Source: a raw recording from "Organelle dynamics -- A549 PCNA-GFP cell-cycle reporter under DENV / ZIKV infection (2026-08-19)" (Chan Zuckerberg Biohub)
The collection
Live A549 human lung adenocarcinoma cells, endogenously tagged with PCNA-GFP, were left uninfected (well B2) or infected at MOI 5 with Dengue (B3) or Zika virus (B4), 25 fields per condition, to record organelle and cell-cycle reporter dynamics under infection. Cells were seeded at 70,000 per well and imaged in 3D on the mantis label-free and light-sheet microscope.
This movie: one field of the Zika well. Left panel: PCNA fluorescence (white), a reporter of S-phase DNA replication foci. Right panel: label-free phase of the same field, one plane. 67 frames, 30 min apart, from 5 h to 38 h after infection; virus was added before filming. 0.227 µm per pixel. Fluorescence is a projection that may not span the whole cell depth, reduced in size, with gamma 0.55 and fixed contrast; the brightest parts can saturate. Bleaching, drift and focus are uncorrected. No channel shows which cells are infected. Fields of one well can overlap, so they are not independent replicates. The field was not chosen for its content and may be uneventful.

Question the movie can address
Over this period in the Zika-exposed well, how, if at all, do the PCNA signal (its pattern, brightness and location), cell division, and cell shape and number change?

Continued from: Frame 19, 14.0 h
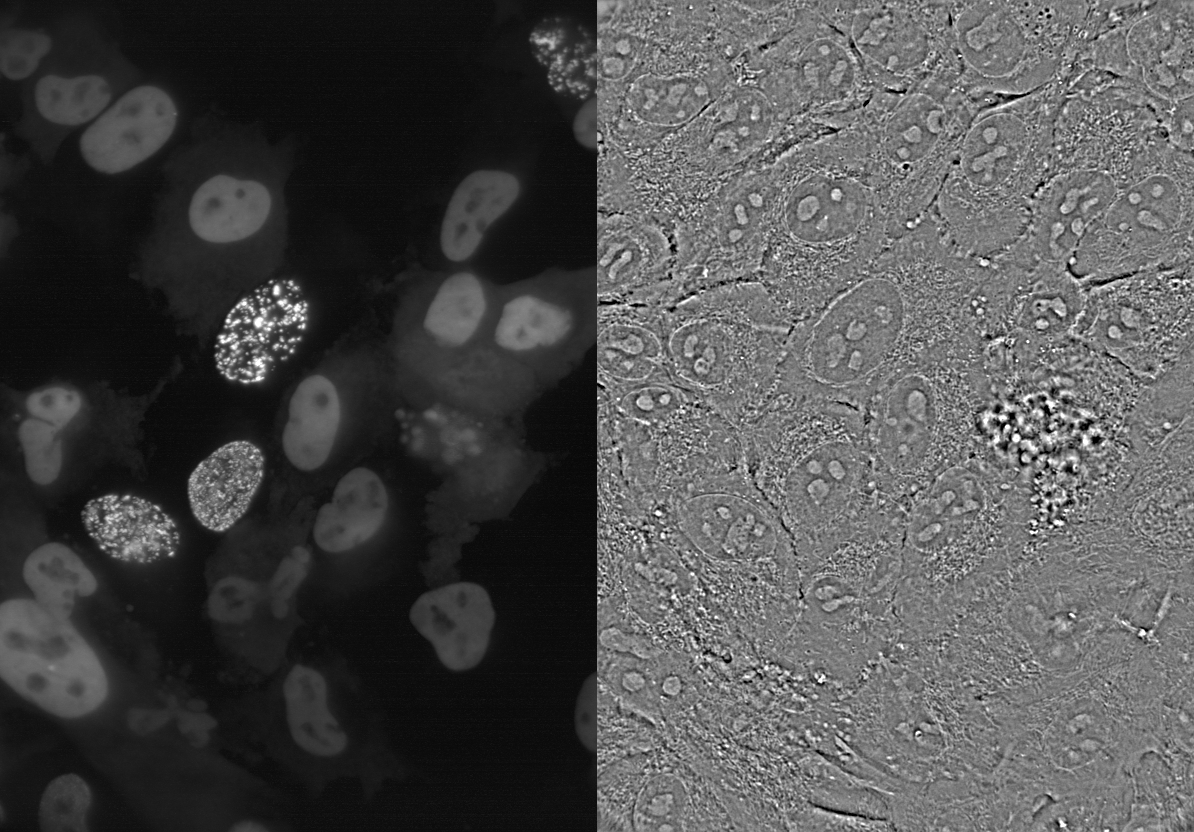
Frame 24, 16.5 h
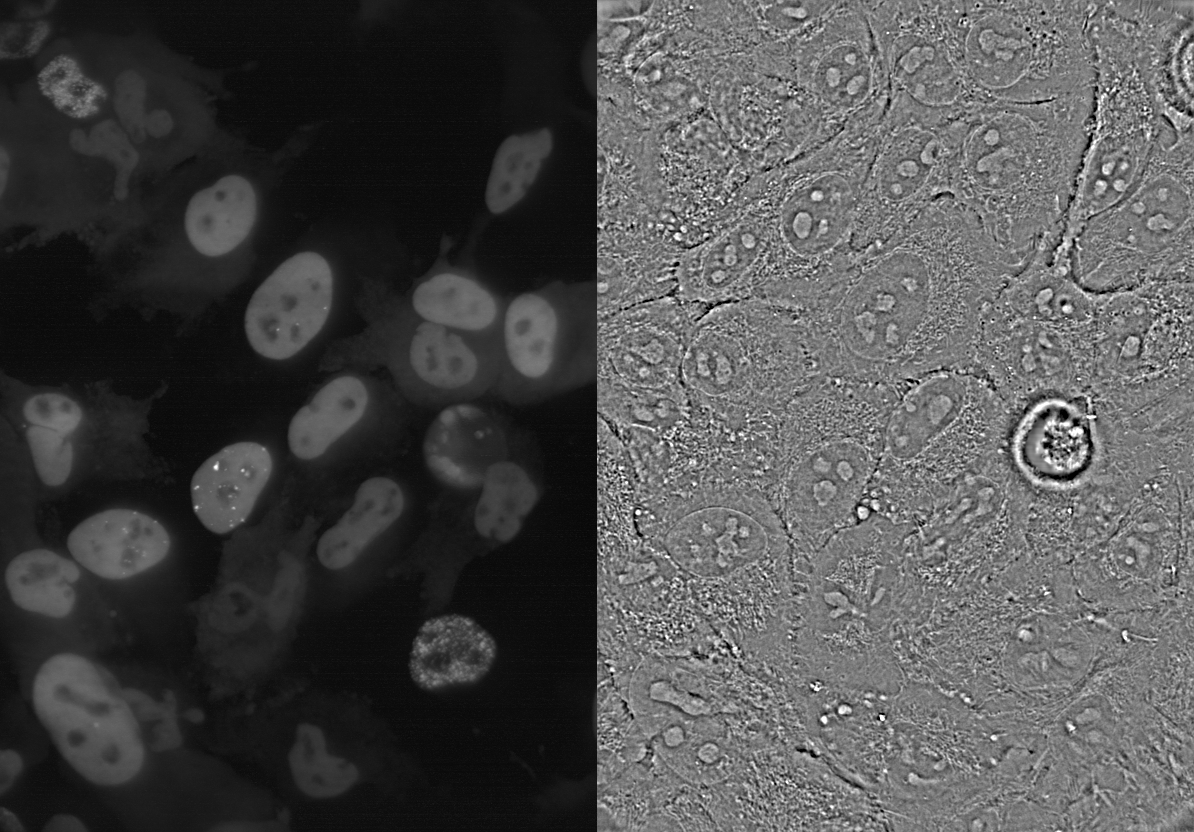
Cells are now passing through every stage of the cycle. Both separate neighbours, the upper oval nucleus and the upper-right-edge nucleus finish or nearly finish bulk replication. Large late-S foci give way to scattered points or smooth PCNA, usually within 30 to 60 minutes, as clamps unload; a few residual foci suggest last-replicating sites. The right-hand neighbour, which entered S phase at 5.5 h, took about 11 h.

The upper-left nucleus, smooth since about 13 h, confirms the G2 reading. Its cell rounds up at 15 h with PCNA dispersed, cleaves while blebbing by 15.5 h, and by 16.5 h has two dim, irregular daughter nuclei. G2 therefore lasted roughly 2 to 2.5 h.

S-phase entry also continues. A smooth nucleus beside that cell, born in the left-edge division at 8 h, gains speckles by 15 h, after about 7 h in G1. The lower-right one, born at the right edge at about 6.5 h, speckles faintly at 16 h and clearly at 16.5 h, after nearly 10 h. The daughters born beside the debris have re-imported PCNA.

The apoptotic remains give way to a smooth, phase-bright sphere with patchy rim PCNA, possibly fragments swelling in secondary necrosis or being engulfed. Its signal recovers, so the earlier fading was not all true loss.

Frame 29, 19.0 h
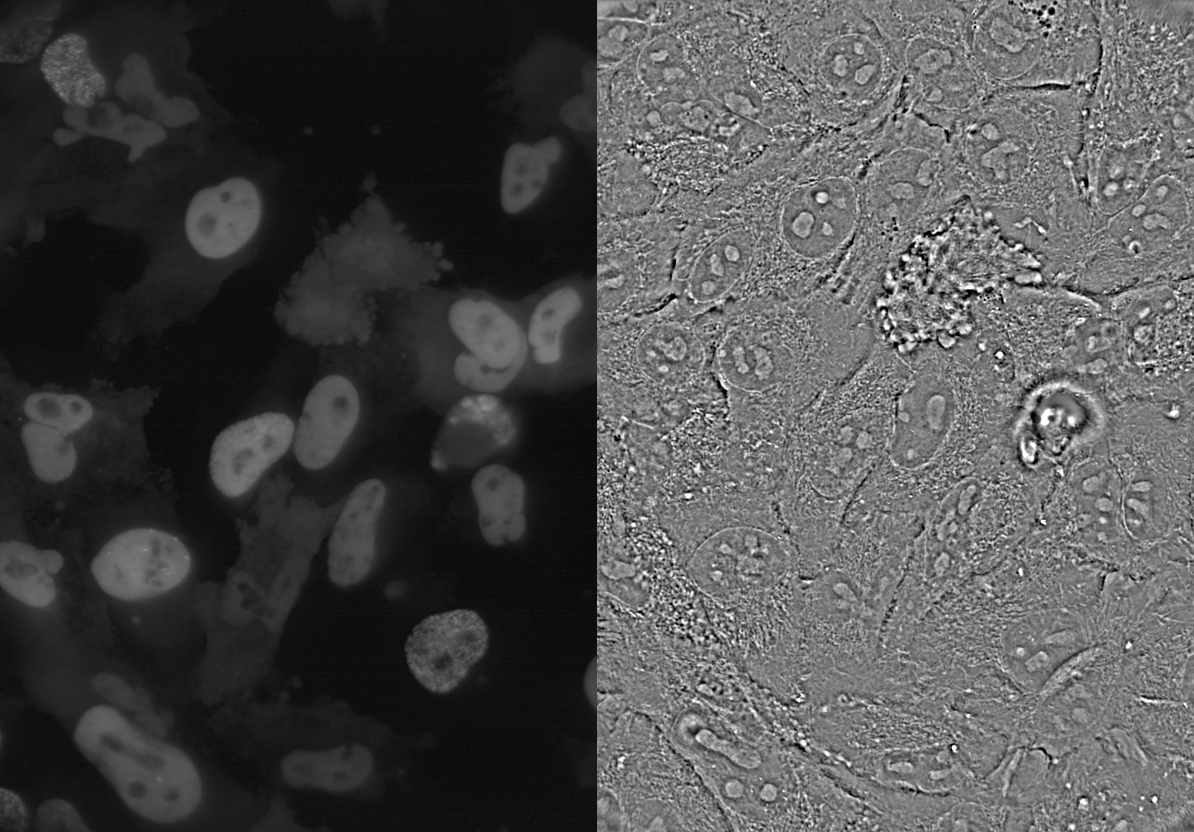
The upper oval cell has completed G2 and gone through mitosis. After a few residual foci, its nucleus is smooth at 17.5 h, then contracts and looks mottled at 18 h, probably as chromatin condenses in prophase. By 18.5 h, some 3.5 to 4 h after bulk replication ended, it is a sphere filled with PCNA except for a dark bar, the metaphase plate. At 19 h two granular, heavily blebbing lobes are spreading, so it has probably cleaved. Daughter nuclei cannot yet be made out, so failed division or death is not excluded. Vigorous blebbing also accompanied earlier exits that produced living daughters.

The nucleus that still held a few bright late-S foci at 16.5 h lost them within 30 minutes, finishing replication. Its texture roughens again at 19 h, perhaps heralding prophase. Its left-hand neighbour keeps small foci near its nucleoli throughout, so late replication or repair persists there. The two newer S-phase nuclei stay finely speckled, and another at the lower-left edge seems to have joined them.

The irregular nuclei of the 15.5 h daughters stay lobed as PCNA returns. The dead-cell sphere persists, deformed but uncleared.

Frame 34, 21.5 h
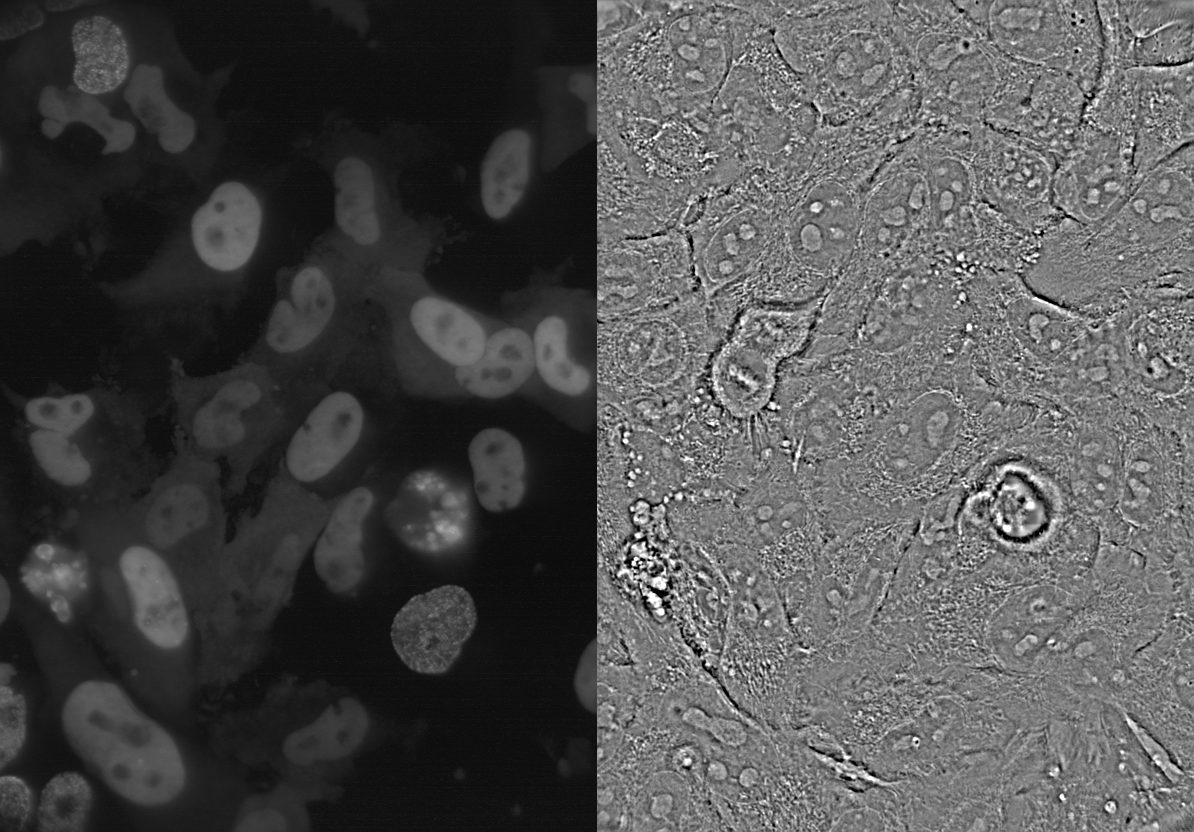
Both mitoses under way at 19 h produce two attached daughters, so division still works. The blebbing cell had cleaved: its daughters show nuclei by 19.5 h that keep regaining PCNA, one deeply cleft. The roughened nucleus was indeed preparing to divide, reaching metaphase at 19.5 h, about 3 h after it finished replicating, and separating by 20 h. Its daughters re-spread, and by 21.5 h two dim nuclei, one curved, are re-importing PCNA. Lobed nuclei recur after blebbing exits, possibly from uneven envelope reassembly or missegregation.

PCNA-dark cells also cycle. Phase shows one near the upper right rounding and splitting in two by 21 h, and another with a metaphase plate at 21.5 h.

A second clear death occurs at the left edge. It is the notched daughter of the late mitosis seen at 5 h, misshapen ever since: its smooth nucleus, intact at 20.5 h, breaks into PCNA-filled fragments in a blebbing cell by 21 h. This again favours apoptosis and hints that the faulty division, some 16 h earlier, left lasting damage; there is no specific viral sign.

The nucleus with persistent perinucleolar foci becomes smooth, probably completing S phase. The two finely speckled nuclei continue replicating, joined by two at the lower-left edge, and the older dead cell persists uncleared.

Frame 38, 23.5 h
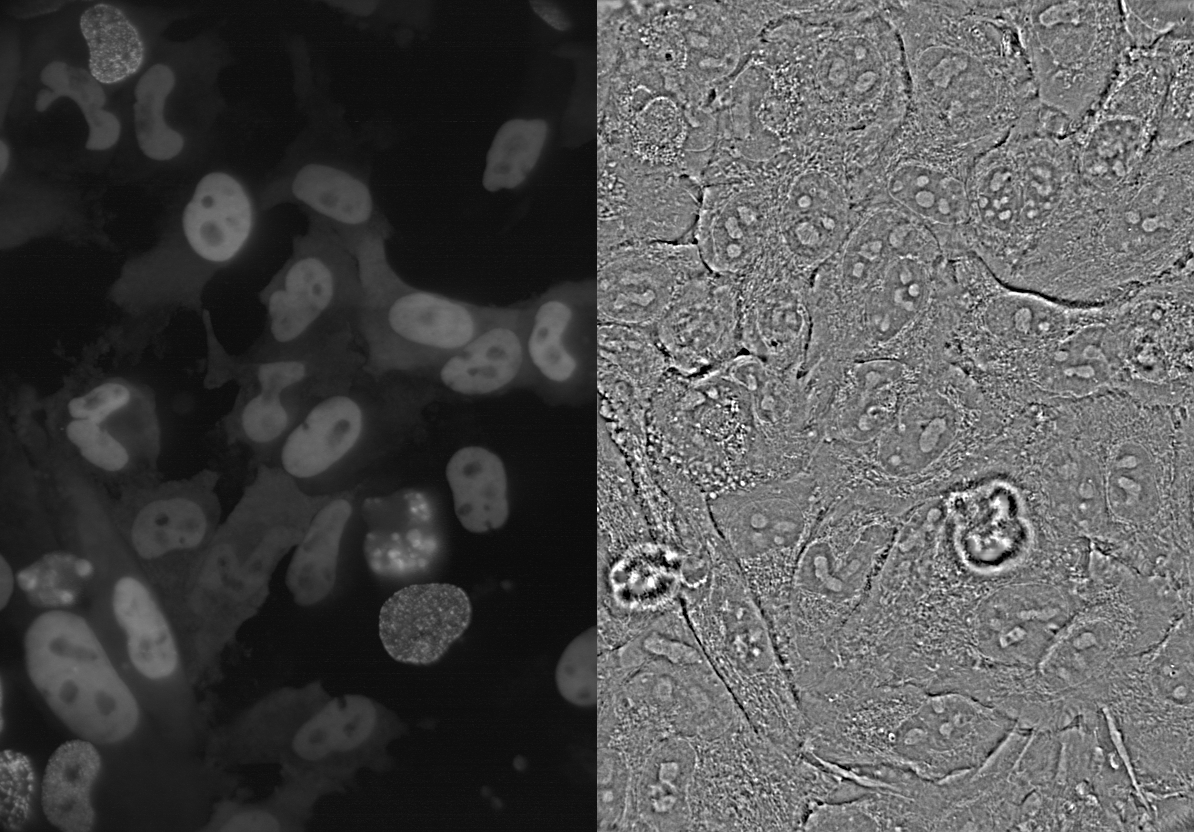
The layer keeps cycling, while some nuclei change shape after mitosis without rounding out. Of the sisters from the 20 h division, one has rounded out, with PCNA re-imported around clear nucleoli. The curved one pinches into a dumbbell by 23–23.5 h, so misshaping here grows after mitotic exit. One upper-left daughter also bends into a C, and the two-lobed nucleus at the left, the other daughter of the 5 h mitosis, opens into a V around cytoplasm. In A549 cells Zika's replication vesicles come to cluster on one side of the nucleus [PMC13288479], and such a mass could perhaps press on it. Missegregation or cytoskeletal force could do the same, and nothing here marks virus.

The PCNA-dark metaphase cell has flattened by 22 h, probably having divided, though its daughters are hard to assign. The lower-right S-phase nucleus now shows coarser, brighter foci, so replication is advancing some 7 h after its entry.

The newer apoptotic cell compacts into a rounded body and loses about a third of its PCNA signal, keeping bright granules, while the older one still changes shape, uncleared. No new death or clear S-phase entry appears.

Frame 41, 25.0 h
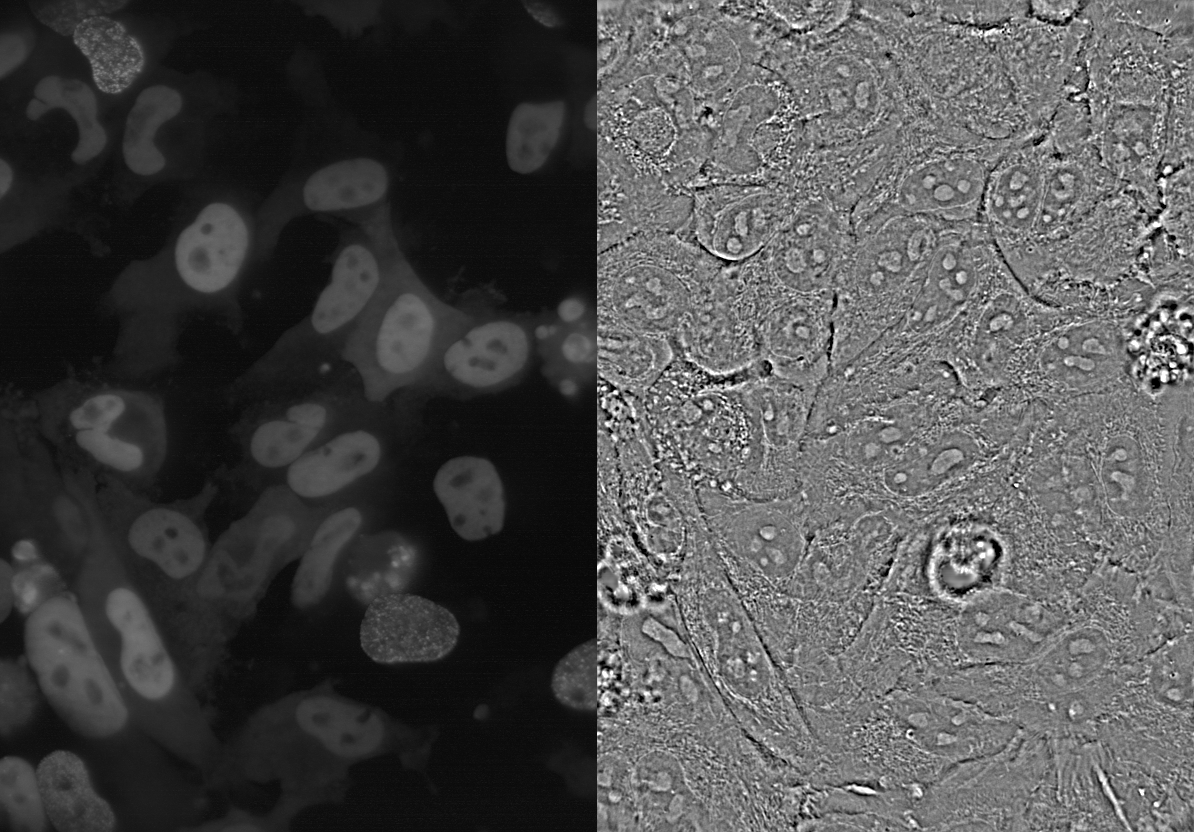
A third clear death occurs, at the right edge. A smooth, indented nucleus, intact at 23.5 h, is broken up by 24 h in a blebbing, granular cell, and by 25 h PCNA fills rounded fragments, again favouring apoptosis. Like the second cell to die, it had a misshapen nucleus without S-phase foci, but other misshapen nuclei persist, so shape alone does not predict death. A fourth cell may be dying at the left edge, where a granular mass with diffuse PCNA appears at 24.5 h. The losses may be quickening, but the counts are small and virus is unproven as the cause.

Deformation is not one-way: the dumbbell sister's lobes fold back together into a compact, cleft nucleus, and another folded nucleus fills out, while the C and V shapes persist.

Replication continues. A lower-left-edge nucleus clears its bright late foci by 25 h, entering G2, while its neighbour stays speckled. The top-left speckled nucleus gains coarser foci, and the lower-right one stays in S phase. A smooth right-edge nucleus turns finely mottled at 25 h, probably entering S phase. It is the probable sister of the lower-right nucleus, so its G1 lasted about 18 h against nearly 10 h.

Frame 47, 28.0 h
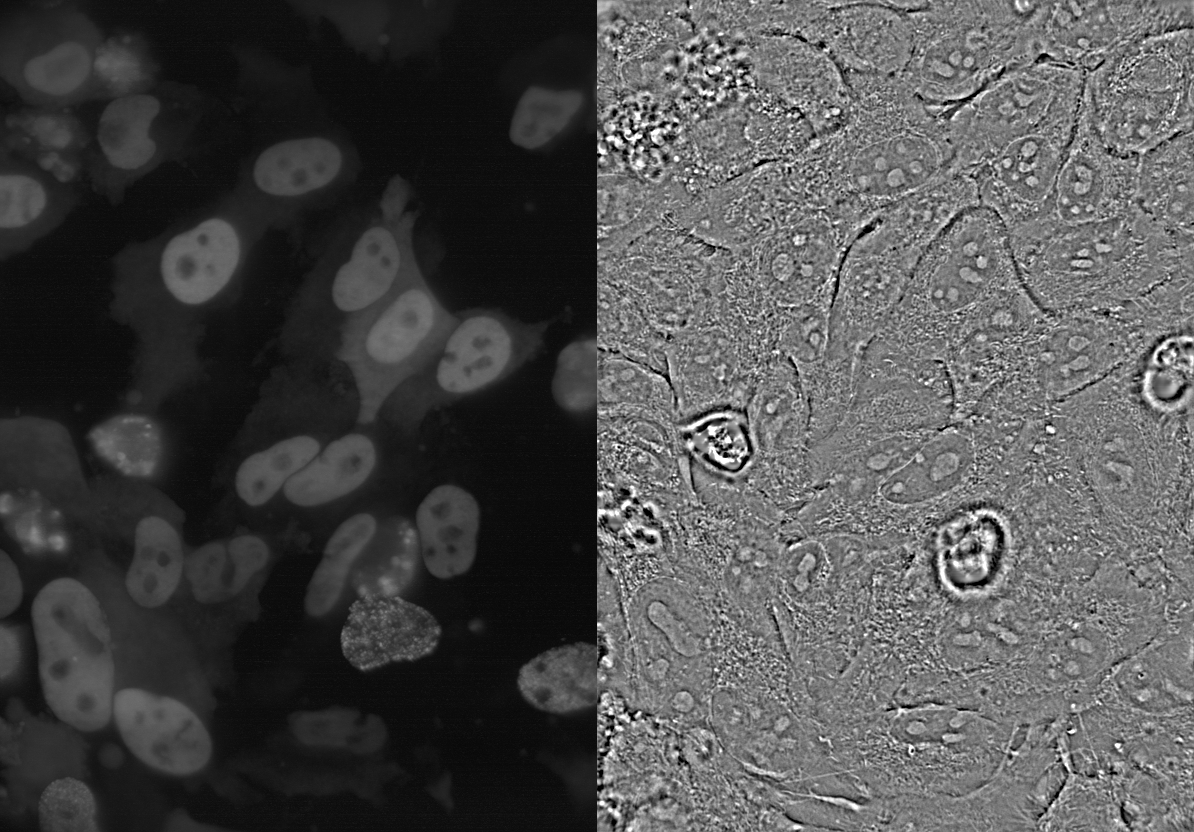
Cell death has accelerated, while replication and division continue. The left-hand V-shaped nucleus collapses between 26 and 26.5 h into PCNA-filled fragments in a blebbing cell, then compacts by 28 h; both daughters of the 5 h mitosis are now dead. Two upper-left neighbours follow: the speckled S-phase nucleus shrinks and loses its foci by 26.5 h as its cell blebs, then breaks up, and the C-shaped nucleus fragments by 27.5 h. The left-edge mass from 24.5 h has rounded into a phase-bright sphere with diffuse PCNA, supporting a fourth death before these three.

Two long-deformed nuclei died, which links lasting misshaping with death. Missegregation or Zika-induced stress could underlie both, yet a replicating cell died too and other folded nuclei have filled out. Clustering near earlier deaths could reflect local viral spread, which is untested.

The lower-left nucleus that finished S phase at 25 h disappears by 27.5 h as its cell rounds into a large disc and then flattens, probably dividing after about 2.5 h in G2. A PCNA-dark cell contracts at 27 h and splits by 27.5 h, and another rounds up near the top. The lower-right nucleus remains speckled about 11.5 h after S-phase entry, close to the 11 h of an earlier nucleus. The right-edge nucleus now has distinct foci, confirming entry.

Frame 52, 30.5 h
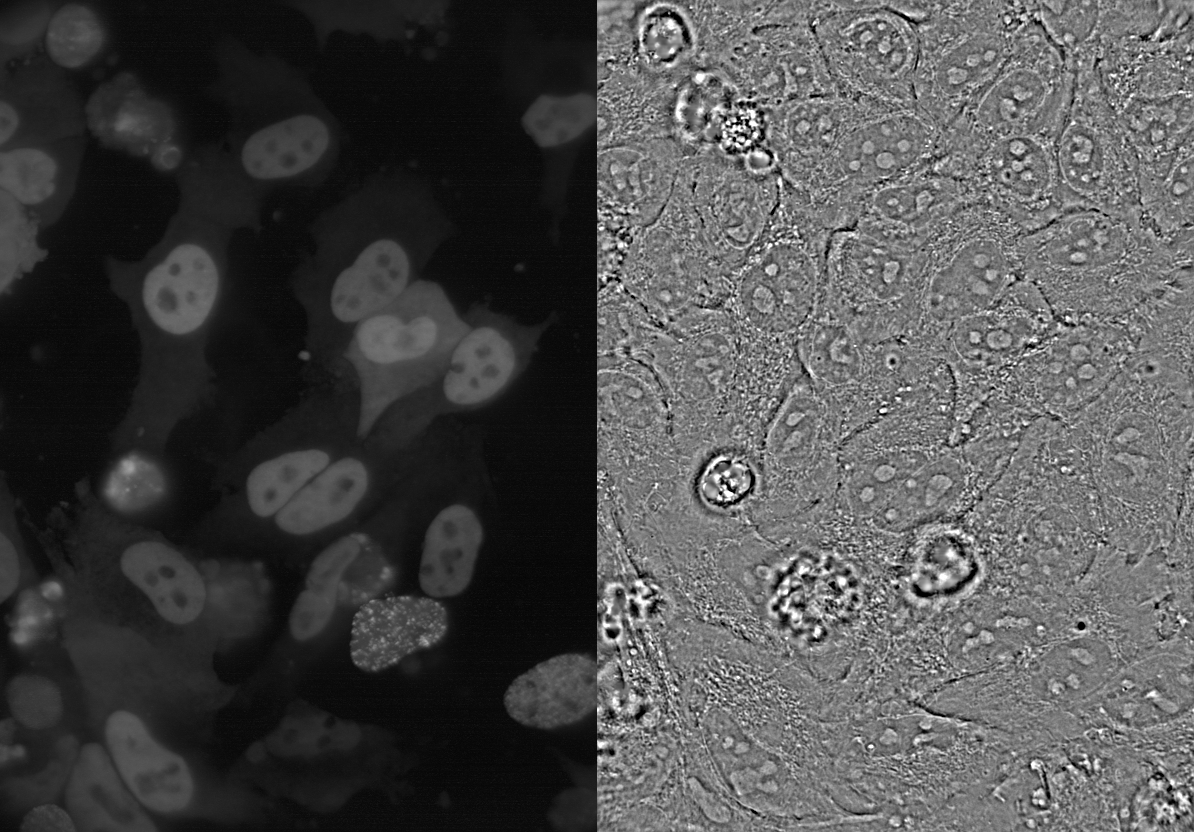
Misshapen nuclei continue to die while the layer stays attached. A dim, folded nucleus left by the three-way mitosis at 8 h is intact at 29 h. By 29.5 h its cell is blebbing heavily and PCNA lies in a granular mass, which is dim and diffuse by 30.5 h. Another daughter of that mitosis, with a dim, notched nucleus, still lies flat below it. By contrast, both sisters of the 20 h division survive: the former dumbbell has filled out to a smooth oval beside another nucleus, and its rounder sister lies next to the dying cell. A deformed nucleus that recovers its shape is thus not doomed.

The crescent-shaped upper-left nucleus also shrinks by 29.5 h and breaks up by 30 h. Its sister was the C-shaped nucleus that fragmented at 27.5 h, so both daughters of the 15.5 h division are lost. This strengthens the link between lasting misshaping after mitosis and apoptosis, with unequal chromosome segregation a possible cause. A PCNA-dark cell at the lower-right edge becomes granular and may be dying too.

The lower-right nucleus still holds bright foci 14 h after entry, longer than the 11 h S phase completed earlier here, so replication may be slowed or stalled. The later right-edge nucleus stays speckled; smooth nuclei stay smooth, and no clear mitosis appears.

